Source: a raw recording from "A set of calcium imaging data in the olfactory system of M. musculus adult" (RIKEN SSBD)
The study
In vivo two-photon GCaMP imaging of the adult mouse olfactory system, from sensory neurons to mitral/tufted cells, comparing activity under different nasal airflows and with odors at several dilutions.

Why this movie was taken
It is one recording of a series giving amyl acetate/valeraldehyde mixtures under periodic (artificial sniff) or continuous airflow. Here: olfactory bulb mitral/tufted cells (dendrites in glomeruli, inferred), mixture 'VALaa' 1:100000 (proportions unknown), continuous airflow (inferred from the label); the odor itself may be pulsed. GCaMP variant is not recorded. Both panels show the same 509 x 24 µm strip, 0.66 µm per pixel before 3x enlargement. Top: fluorescence (gray, lightly smoothed). Bottom: dF/F against the mean of 41-46 s (4 µm blur): black no change, red +30%, yellow +80%, white +150% or more, blue -25%, cyan -50%. 188 frames, 0.106 s apart, each the mean of 3 scans, covering 41.0-60.8 s of a 315 s recording. Stimulus times are not recorded; first of six odor presentations is put at about 48 s, inferred from other sampled trials. No motion or bleaching correction; detector offset not subtracted. The recording was not chosen for its content and may be uneventful.

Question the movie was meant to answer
Does mitral/tufted cell fluorescence change around the inferred odor time under continuous airflow, and if so where, when and in which direction?

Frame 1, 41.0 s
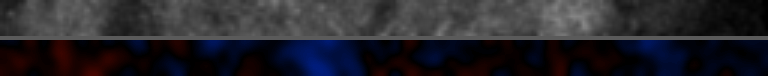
Mitral and tufted cells are the output neurons of the olfactory bulb. Each normally sends its apical dendrite into one glomerulus, where axons of sensory neurons sharing one odorant receptor release glutamate onto it, while periglomerular and granule cells inhibit it. Calcium entering during depolarisation and spiking brightens GCaMP, so the signal follows activity with a lag; a fall can mean that inhibition, or loss of excitatory drive, has lowered ongoing firing. Sniffing normally delivers input in bursts, partly because airflow itself can excite sensory neurons mechanically. Continuous flow removes that imposed rhythm, and the experiment asks how these cells then report a dilute amyl acetate/valeraldehyde mixture.

The cells are now in their pre-odor state, about 7 s before the inferred presentation. Broad patches of resting GCaMP fluorescence separated by dimmer gaps are probably dendritic tufts in neighbouring glomeruli; no cell bodies can be identified with confidence. Activity is uneven: one territory roughly 50 µm wide sits modestly below its own 41-46 s mean, while tissue near one end is slightly above. Such territory-sized deviation fits tufts sharing spontaneous input, with this one at a low point, but small tissue movement or photon noise could contribute in a single frame.

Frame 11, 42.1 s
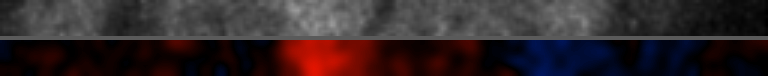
One glomerular territory is firing in brief spontaneous bursts, well before the inferred odor time. The roughly 60 µm patch that sat below its mean at 41.0 s brightens by about 12% near 41.5 s, returns to or below baseline by 41.7-41.8 s, then rises more strongly by 42.1 s, to about +20% on average and nearly +30% at its brightest. Its whole width brightens together and mostly stops at its borders, as expected if mitral and tufted dendrites in one glomerulus share input. Electrical coupling, glutamate spillover and external tufted cell bursting synchronise such dendrites in other bulb recordings and may do so here.

The neighbouring territory rises faintly with both bursts. A brighter, more distant one is already about 8-13% low at 41.3-41.4 s, before the first burst begins, and dips again with the second, so these glomeruli are not driven in unison. Inhibition from the bursting glomerulus could not have started the first dip, which makes independent input timing more likely. The dim gap between territories stays put, which argues against sideways movement, but breathing-related focus shifts remain possible. The earlier low now looks like part of this fluctuation.

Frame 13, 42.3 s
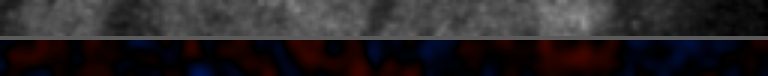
The burst in the active glomerulus ends within about 0.2 s. Its fluorescence is still clearly raised at 42.2 s but only slightly above baseline by 42.3 s, fading across the whole territory, so its mitral and tufted dendrites probably stop firing together. Calcium pumps and exchangers would then clear the dendrites, and periglomerular inhibition may help end the burst. The neighbour's faint rise has already gone by 42.2 s.

The more distant bright glomerulus moves the other way, staying below its mean through 42.2 s and rising slightly above it at 42.3 s. This could be release from lateral inhibition or simply its own next burst; one exchange cannot separate them.

Such a fast fall would suit a quick GCaMP variant and a small calcium load. With the variant unknown, it also keeps a brief focus shift possible, although the territory borders hold their positions. All this precedes the inferred odor, so it counts as baseline variability.

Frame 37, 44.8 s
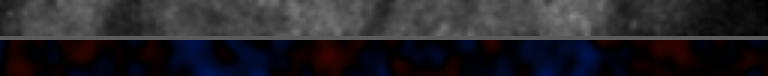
The mitral and tufted cells remain in fluctuating baseline activity, and no territory repeats the strong burst of 42.1 s. The middle glomerulus that fired it stays quieter than its own mean for most of this time, falling to about -9% at 43.4 s and -11% at 44.5 s, then recovering to slightly raised within 0.2 s. During the second low its immediate neighbours stay near their means and the bright glomerulus is slightly raised, so a pause in this glomerulus's own ongoing firing is the simplest reading.

Around 43.5-43.6 s a shallower dip of about 3-7% spreads across several neighbouring territories, including the distant bright glomerulus, and recovers by 44.0 s. Glomeruli with separate receptor inputs need a common cause to dip together. Bulb-wide inhibition, falling neuromodulatory drive or a pause in airflow-driven input could do this, but a brief focus shift from breathing is at least as likely, since the dip crosses glomerular borders.

The bright glomerulus goes from above its mean at 43.8-43.9 s to slightly below it at 44.8 s. Its timing relative to the middle one is not consistent, which gives no support to inhibition between the two. No odor-like rise appears.

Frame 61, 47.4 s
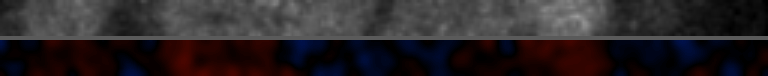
The mitral and tufted cells keep fluctuating glomerulus by glomerulus, with no clear odor response as the inferred presentation approaches. The bright glomerulus shows the most regular changes, swinging between about -8% and +7%, with high points near 45.0, 45.8, 46.4 and 47.4 s. Its dendrites change together across most of its width, and the swings return loosely every 0.6-1 s. Leftover breathing-related airflow or tufted-cell bursting could pace such a rhythm in the absence of imposed sniffs; it is weak, and does not run through all glomeruli together.

The middle glomerulus dips to about -8% at 45.5 s, independently of the bright one. The broad territory between the end and middle glomeruli rises only faintly, by about 4-6%, at 45.6, 46.9 and 47.4-47.5 s. This patchwork argues against one uniform focus shift, though local tissue movement could still contribute.

The paired rise of about 5% at 47.4 s, in the bright glomerulus and the broad territory, could be an early response if the odor time is off, but it is within the earlier spontaneous range, so baseline activity is the safer reading.

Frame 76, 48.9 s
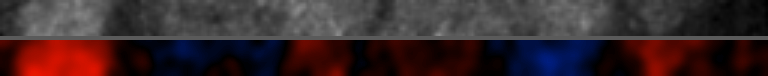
One glomerulus, about 60 µm wide and near the end of the strip farthest from the bright one, has just become strongly active, making it the first candidate odor response. Its mitral and tufted dendrites are near their mean at 48.6 s, then brighten together to about +30% at 48.9 s, within its borders. Synchronous firing driven by newly arrived receptor input would fit, about 0.9 s after the inferred odor time. However, the spontaneous burst at 42.1 s was about as large, so only persistence or repetition would separate the two.

Other glomeruli differ. A middle one is low at 47.9-48.2 s, bursts at 48.4 s and is modestly raised again at 48.9 s. The bright one rises at 48.2 s, then is below its mean at 48.6 and 48.9 s, while dim tissue beyond it brightens. Because the bright one's dip precedes the new rise, inhibition from that distant glomerulus need not explain it. The mixed signs argue against one uniform focus shift. The paired rise at 47.4 s had gone by 47.6 s, supporting its baseline reading.

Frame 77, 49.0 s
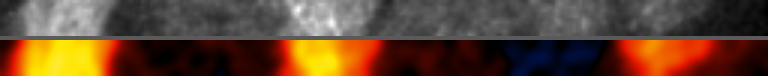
Mitral and tufted cells in three separated glomeruli now fire strongly together, the best evidence so far for an odor response, about 1 s after the inferred presentation. The end glomerulus climbs from about +30% to +80% in one 0.1 s step. A middle one jumps from slightly raised to a similar level, strongest on the side facing the end glomerulus. The dim tissue beyond the bright glomerulus, which now looks like a glomerulus itself, reaches roughly +50%.

These rises exceed the spontaneous burst at 42.1 s and stop near glomerular borders, while tissue between them stays close to baseline. Receptor-specific input would produce this pattern, with sensory axons releasing glutamate onto selected tufts; a uniform focus shift would not. The staggered start, with the end glomerulus ahead, may reflect different receptor sensitivity.

The bright glomerulus remains slightly low, but less so than at 48.9 s, so stronger activity elsewhere has not deepened any inhibition there. Persistence is still untested.

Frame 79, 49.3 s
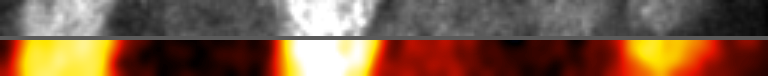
The three responding glomeruli are now sustaining their activity, which strengthens the odor reading: the burst at 42.1 s faded within about 0.2 s, whereas these rises have held or grown. Their time courses differ. The end glomerulus, first to respond, levels off near +90-100% by 49.2 s. The middle one overtakes it, passing +150% across most of its width by 49.3 s, so its mitral and tufted dendrites are probably still firing and loading calcium. The glomerulus beyond the bright one settles near +80% in a core, with a weaker flank. Different receptor affinity and local inhibition could set these plateaus, although resting fluorescence also affects dF/F.

The territory beside the middle glomerulus, on the side toward the bright one, rises to about +20-25% at 49.3 s. The tissue on the other side does not, which favours weak recruitment over stray light, but this is a single frame. The bright glomerulus has returned to baseline, so its earlier dip was not sustained odor-evoked suppression.

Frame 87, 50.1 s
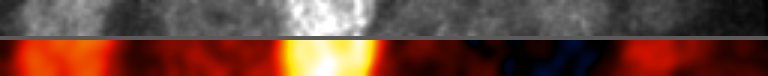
All three odor-responsive glomeruli dip and then respond a second time, so their mitral and tufted cells are driven in two waves rather than one steady plateau. The end glomerulus falls from about +100% to +60% by 49.6 s and climbs back to +96% at 49.8 s; the one beyond the bright glomerulus goes from about +70% to +28% and back to +62% in step with it. The middle one follows a frame later and more shallowly, from beyond +140% to about +110% at 49.7 s and back to +134% at 49.9 s. The two waves peak about 0.6 s apart.

Glomeruli nearly 400 µm apart share this timing while the bright glomerulus between them stays near its mean, which argues against a focus shift. Odor arriving in two pulses, breathing drawing it in, or a network rhythm could set it; another continuous-airflow recording of the same strip shows the same two waves.

After the second wave the outer two decline first, to about +41% and +22% by 50.1 s, while the middle one still holds +121%. Stronger or longer-lasting receptor drive, or slower calcium clearance from a larger load, could explain its persistence.

Tissue between the end and middle glomeruli rises to about +18% by 50.0 s as the end one fades, suggesting delayed weak recruitment rather than stray light. The territory on the middle one's other side peaks near +21% at 49.4 s and then stays at about half that.

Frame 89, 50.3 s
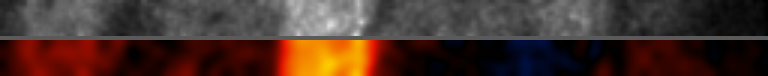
The odor-responsive glomeruli are now losing their drive. Fluorescence in the middle one, which had outlasted the others, falls in two steps from about +120% through +93% to roughly +60% by 50.3 s. The end glomerulus, already declining since 49.8 s, drops from about +40% to +16%, and the one beyond the bright glomerulus from +22% to +7%. Each loses half or more of its signal in 0.2 s, so their mitral and tufted cells have probably cut their firing sharply while calcium is cleared. A focus shift alone is unlikely, because the middle one's borders and bright internal structures stay in place.

The outer two began their fall about 0.2-0.3 s before the middle one, which could reflect weaker receptor drive ending sooner or a smaller calcium load clearing sooner. Odor ending, common inhibition or a trough before another wave could explain the shared loss; only the next second can show whether activity rebounds. The territory between the end and middle glomeruli also fades, from about +17% to +6%, as expected if its weak activity depended on the same odor.

The bright glomerulus dips by about 7% for a single frame at 50.2 s and is mostly back by 50.3 s, well within its baseline fluctuations, so it gives no evidence of inhibition.

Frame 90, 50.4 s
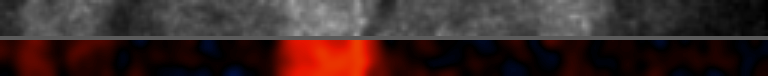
The middle glomerulus is still losing calcium, and its mitral and tufted dendrites have probably almost stopped firing. Its signal falls from about +60% to +32% in 0.1 s, across the whole width and within unchanged borders. It loses nearly half of what remains in this step, compared with about a quarter and then more than a third in the two before. This acceleration suggests that some firing still replenished dendritic calcium earlier and has now largely ceased, leaving pumps, exchangers and GCaMP unbinding to set the decay; a lower but continuing firing rate remains possible.

The other two responders are nearly at baseline: the end glomerulus keeps only weak patches, averaging about +7%, and the one beyond the bright glomerulus is within noise. No third wave has appeared, which makes odor ending somewhat more likely than a trough between waves, although 0.1 s is too short to decide.

The bright glomerulus is at its mean, unaffected by the others' decline.

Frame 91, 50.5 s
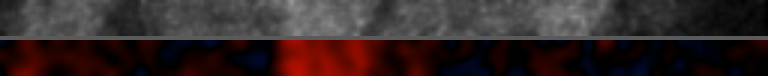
The middle glomerulus is completing its shutdown: its mitral and tufted dendrites lose about half their remaining signal in 0.1 s, from roughly +32% to +17%, across their whole width and within unchanged borders. The side facing the end glomerulus keeps slightly more signal, as it did at onset, but the difference is small.

The fractional loss is about the same as in the previous step, nearly half each time. A constant fraction is what clearance at a fixed rate would give, so firing has probably almost stopped and the decay, with a time constant near 0.17 s, now reflects calcium extrusion and GCaMP unbinding. GCaMP's cooperative calcium binding, or decay toward a level below baseline, could still steepen the tail. Loss this fast favours quick calcium clearance and a fast sensor.

The end glomerulus is down to about +5% and the one beyond the bright glomerulus stays at baseline. No rebound appears, still favouring odor ending over a trough between waves. Faint rises beside the middle glomerulus and in the bright one are within baseline flicker.

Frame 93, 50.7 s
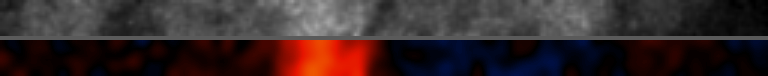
The middle glomerulus has started firing again, so its shutdown was not complete: its signal stops falling at about +17-18% by 50.6 s, then climbs to about +32% on average, and over +40% in its core, by 50.7 s. The whole width brightens within unchanged borders and most strongly toward the end glomerulus, as at onset, so the same mitral and tufted dendrites are probably loading calcium again.

The other two responders stay near baseline, so this is not a third shared wave. Residual odor on the most strongly driven receptor, intrinsic bursting of external tufted cells, or release from inhibition could re-excite this glomerulus alone. Measured from its trough the rise is smaller than the spontaneous burst at 42.1 s, so a chance burst on top of the decaying response is also possible. Odor ending remains plausible for the outer two.

The bright glomerulus and the territory between it and the middle one slip only about 3% below their means as the middle one rises, too little to read as inhibition.

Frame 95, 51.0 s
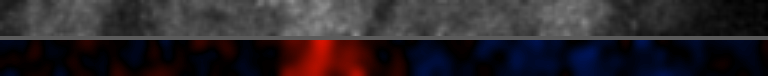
The middle glomerulus's renewed firing was only a brief burst. Its signal is already falling at 50.8 s and is down to about +15% by 51.0 s, with a somewhat brighter core. Its borders hold, so this is probably calcium clearing after a short volley in the mitral and tufted dendrites, on top of what remains of the odor response. The slightly uneven fade could mean that some dendrites within the tuft carried more calcium, but the difference is near noise.

The end glomerulus and the one beyond the bright glomerulus stay near baseline, so a shared rebound is now less likely. An isolated after-burst, driven by residual odor or intrinsic excitability, fits better, but a spontaneous burst remains possible.

The bright glomerulus is lowest, about -9%, just after the burst peaks, and is back to about -5% at 51.0 s; the territory between it and the middle one dips by only 2-4%. Inhibition following the burst could do this, as could loss of ongoing excitation or a local focus shift; the dip remains within baseline range.

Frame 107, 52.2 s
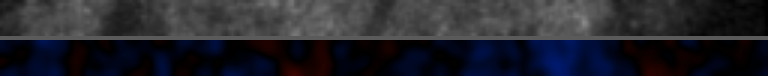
The middle glomerulus bursts once more and then returns to its pre-odor state. Its signal holds near +15-18% until 51.3 s, ebbs to about +7% at 51.5 s, climbs to roughly +21% at 51.8 s across its whole width, and is near baseline by 52.2 s. A second rise about 1.1 s after the one at 50.7 s, with raised signal in between, means its mitral and tufted cells probably stayed excitable for over a second after the main response, through residual odor or intrinsic bursting of tufted cells, though the burst itself is no larger than the spontaneous one at 42.1 s.

The bright glomerulus falls to about -12% at 51.5 s, rises to +7% at 51.7-51.8 s together with the middle one, and is low again by 52.2 s. Both lows come when the middle one is quietest, which weakens the suggestion that the middle glomerulus inhibits it; shared input or a slight focus shift could contribute to the joint rise. The end glomerulus shows only shallow dips, to about -6%, so the odor-evoked pattern has not returned.

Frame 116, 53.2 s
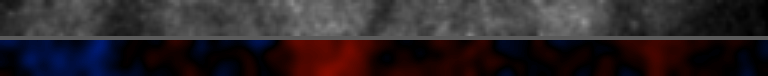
The glomeruli have returned to bursting separately, as before the odor, but the end glomerulus now stays quieter than its own baseline. The bright glomerulus rises by about 6% at 52.4 s. The territory between the end and middle glomeruli then brightens to roughly +10% at 52.6-52.7 s and is nearly flat by 52.9 s. The middle glomerulus jumps to about +11% at 53.2 s, within its borders, with a weaker rise beyond the bright glomerulus. Shared tuft input or tufted-cell bursting probably drives each event; a single focus shift would not produce this sequence.

The middle one dips by about 6% while its neighbour bursts, so lateral inhibition is possible but unproven. Its latest burst, about 1.4 s after that at 51.8 s, resembles spontaneous activity and makes residual odor less necessary.

The end glomerulus stays below its mean in every frame, averaging about -7% and reaching -9% by 53 s, lower for longer than at any time before the odor. The low fills this glomerulus and stops at its borders, while the gap beside it and its neighbour stay level, so tissue drift is unlikely. Receptor adaptation, reduced glutamate release or lingering inhibition could explain it; in other mouse bulb imaging, suppression of these cells nearly always went with reduced glutamate input (PMC8059884).

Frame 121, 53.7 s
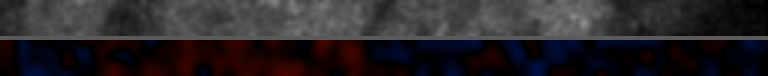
The middle glomerulus finishes another brief burst. Its mitral and tufted dendrites peak near +13% on average, about +20% at the brightest, at 53.3 s, drop to +6% by 53.4 s, and then keep only a weak remnant of 3-5%. The fast fall within steady borders fits a short volley followed by calcium clearance, smaller than the burst at 42.1 s, so no renewed odor drive is needed. The remnant is near noise, too weak to show which dendrites fire longest.

As this burst fades, the bright glomerulus dips by about 7% at 53.5 s and is nearly back by 53.6 s. The territory between the end and middle glomeruli rises faintly at 53.7 s, within baseline flicker.

The end glomerulus's low signal is becoming shallower, from about -8% at 53.3 s to -2% by 53.6-53.7 s. Recovery from adaptation or inhibition would fit better than steady tissue drift, but ordinary fluctuation could also explain it.

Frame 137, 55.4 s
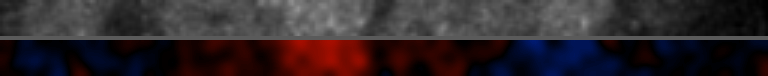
The middle glomerulus fires another brief burst, with no return of the odor-evoked pattern. Its mitral and tufted dendrites show only weak activity from 54.0 to 54.9 s, with small bumps of about +8% at 54.1 and 54.7 s, fall slightly below baseline at 55.1 s, then brighten together to about +16% at 55.4 s within unchanged borders. That is somewhat smaller than the 42.1 s burst and far below the odor response, so spontaneous synchronous input or tufted-cell bursting is enough to explain it.

The dip at 55.1 s is shared by the end glomerulus, the bright one and much of the tissue between, as at 43.5 s, while the responder beyond the bright one rises faintly. Common inhibition followed by rebound could link dip and burst, but a focus shift is equally possible for the dip. The bright glomerulus, low at 53.8-54.0 s and slightly raised at 54.2-54.5 s, is low again from 55.0 to 55.4 s.

The end glomerulus fluctuates, low at 54.0-54.2 s, at its mean at 54.6 s and low at 55.0-55.2 s, but never rises above its mean and averages about -4%. Its post-odor depression therefore persists beneath these fluctuations, shallower than around 53 s, which fits a slow and uneven recovery of input or excitability.

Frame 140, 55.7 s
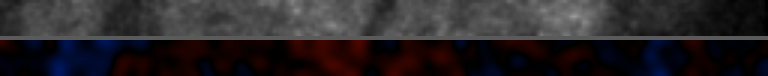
The middle glomerulus's burst is ending, but less cleanly than earlier ones. The signal in its mitral and tufted dendrites drops from about +16% to +9% in the first 0.1 s, is near +12% at 55.6 s with a small brighter core, and is down to about +5% by 55.7 s. A pause in the decay could mean a few late spikes in some dendrites while calcium is cleared, but the core lasts only one frame and could be noise.

The bright glomerulus recovers in parallel, from about 8% low to near baseline by 55.7 s. Relief from lateral inhibition would fit, but at 52.2 s it was low while the middle one was quiet, and here it was already low at 55.1-55.2 s, before the burst, so the link remains inconsistent.

The end glomerulus is near baseline at 55.5 s, then dips on its side toward the middle one. By 55.7 s this dip straddles its border with the dim gap, where slight tissue movement could explain it as well as reduced activity. No odor-like pattern returns.

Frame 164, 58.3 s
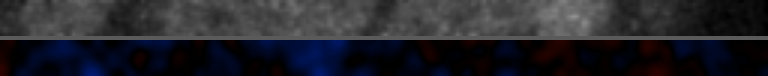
The mitral and tufted cells are back in weak, glomerulus-by-glomerulus fluctuation, with no activity near odor-response size. The middle glomerulus has lost its burst by 55.8 s, is about 4-7% low for most of 56.4-57.1 s, rises to roughly +9% at 57.2-57.3 s and +7% at 58.0 s, then falls to -7% by 58.3 s. The territory on its bright-glomerulus side joins the 57.2-57.3 s rise at about +5%, so shared input could have reached both. The lows probably reflect gaps in ongoing firing; the same glomerulus was similarly low at 41.0 s, so they need not be odor after-effects.

The bright glomerulus swings between about -7% and +5%. It is low with the middle one at 57.0 s, opposite to it at 56.7-56.8 s and raised faintly with it at 57.2-57.4 s, so lateral inhibition remains unproven.

The end glomerulus remains slightly low, averaging about -2.5% and rarely at or above its mean. This is shallower than its -7% soon after the response, as expected if receptor input or excitability is recovering over several seconds, though single frames are within noise. Slight focus shifts could contribute to these small changes.

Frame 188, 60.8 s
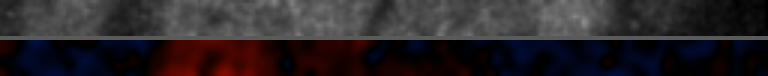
The mitral and tufted cells end the clip in patchy baseline activity, with a modest burst in the territory between the end and middle glomeruli. Its dendrites are near their mean at 60.0-60.4 s and brighten together to about +8-9% at 60.7-60.8 s, much as at 52.6 s, so spontaneous shared input or tufted-cell bursting is enough to explain it.

The middle glomerulus rises by about 8% at 59.7 s, falls to -10% at 60.2 s, rebounds to +6% by 60.4 s and is again slightly raised as its neighbour bursts. The bright glomerulus falls to about -11% at 60.2-60.3 s, overlapping the middle one's low. The end glomerulus and the territory between the two lows hardly change then, so a focus shift is unlikely and a shared lull in input is possible.

The end glomerulus now averages only about -1.5%, so its weak depression after the odor has largely recovered. In this clip, only the joint rise at 48.9-50.5 s in three glomeruli stands far above such fluctuation. It is probably odor-evoked excitation, and the one credible decrease is the end glomerulus's shallow depression afterwards. Repetition at later presentations would be the further test.

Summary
Mitral and tufted cells probably pool receptor-specific input in the glomeruli where their dendrites end, while local interneurons shape their firing; GCaMP reports the resulting calcium with a lag. From 41 to about 48 s, glomeruli fluctuated mostly independently: the middle one burst to about +20% at 42.1 s, and the bright one swung loosely every 0.6-1 s. At 48.9-49.0 s, three separated glomeruli became active together and responded in two waves about 0.6 s apart. The end one reached about +100% and +96%, the one beyond the bright glomerulus about +70% and +60% (an underestimate, because detector offset weighs more in dim tissue), and the middle one passed +150% in its core, eased to about +110% and recovered to about +134%. The outer two declined first; the middle one was still above +100% at 50.1 s, near +32% at 50.4 s and +17% at 50.5 s. It burst weakly at 50.7 and 51.8 s and stayed raised between, then returned to baseline-sized bursts. The end glomerulus stayed slightly low, about -5% around 53 s and -1% by 60 s.

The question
Yes for excitation, with the odor as the probable cause. Fluorescence clearly rises in three glomeruli, beginning about 0.9 s after the inferred odor time and lasting about 1.5 s (48.9 to 50.4 s). Its size, duration and confinement within steady borders exceed baseline fluctuation and argue against a focus shift. The same three glomeruli respond within about 0.3 s of this time in three other recordings of the strip, with the reversed mixture label and with periodic airflow, so the rise is tied to the protocol rather than chance. The bright glomerulus dips at 48.9 s but dips as deeply at other times, so suppression there is unconvincing. The end glomerulus's later low is shallow but outlasts any earlier low and is much deeper, about -20%, under periodic airflow. Continuous airflow leaves the end glomerulus without the strong 0.6 s baseline rhythm seen under periodic airflow. Without recorded stimulus times or an odor-free trial, the cause of the rise is still inferred.

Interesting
1. The response comes in two waves about 0.6 s apart although airflow is labelled continuous and the end glomerulus shows no such rhythm beforehand. The other continuous recording shows the same waves, and the bright glomerulus stays level, so a focus shift is unlikely. Pulsed odor delivery, breathing or a network rhythm could cause it. Confidence in the waves is high, in their cause low. Test: record respiration and odor concentration at the nostril.

2. The end glomerulus and the one beyond the bright glomerulus reach half their rise about 0.04-0.06 s before the middle one, which responds most strongly and longest. The order repeats in the other continuous recording, though the lag is less than one frame; under periodic airflow all three rise within about 0.02 s. Receptor affinity or local inhibition could set it. Confidence is moderate. Test: image faster, with each odor alone at several dilutions and sensory axons labelled too.

3. The end glomerulus is depressed for several seconds after its response, far more under periodic airflow. Adapted sensory neurons that no longer follow airflow would fit, and elsewhere suppression of these cells mostly followed reduced glutamate input (PMC8059884); lingering inhibition is the alternative. Confidence in the depression is moderate, in its cause low. Test: image glutamate and calcium together in this glomerulus.

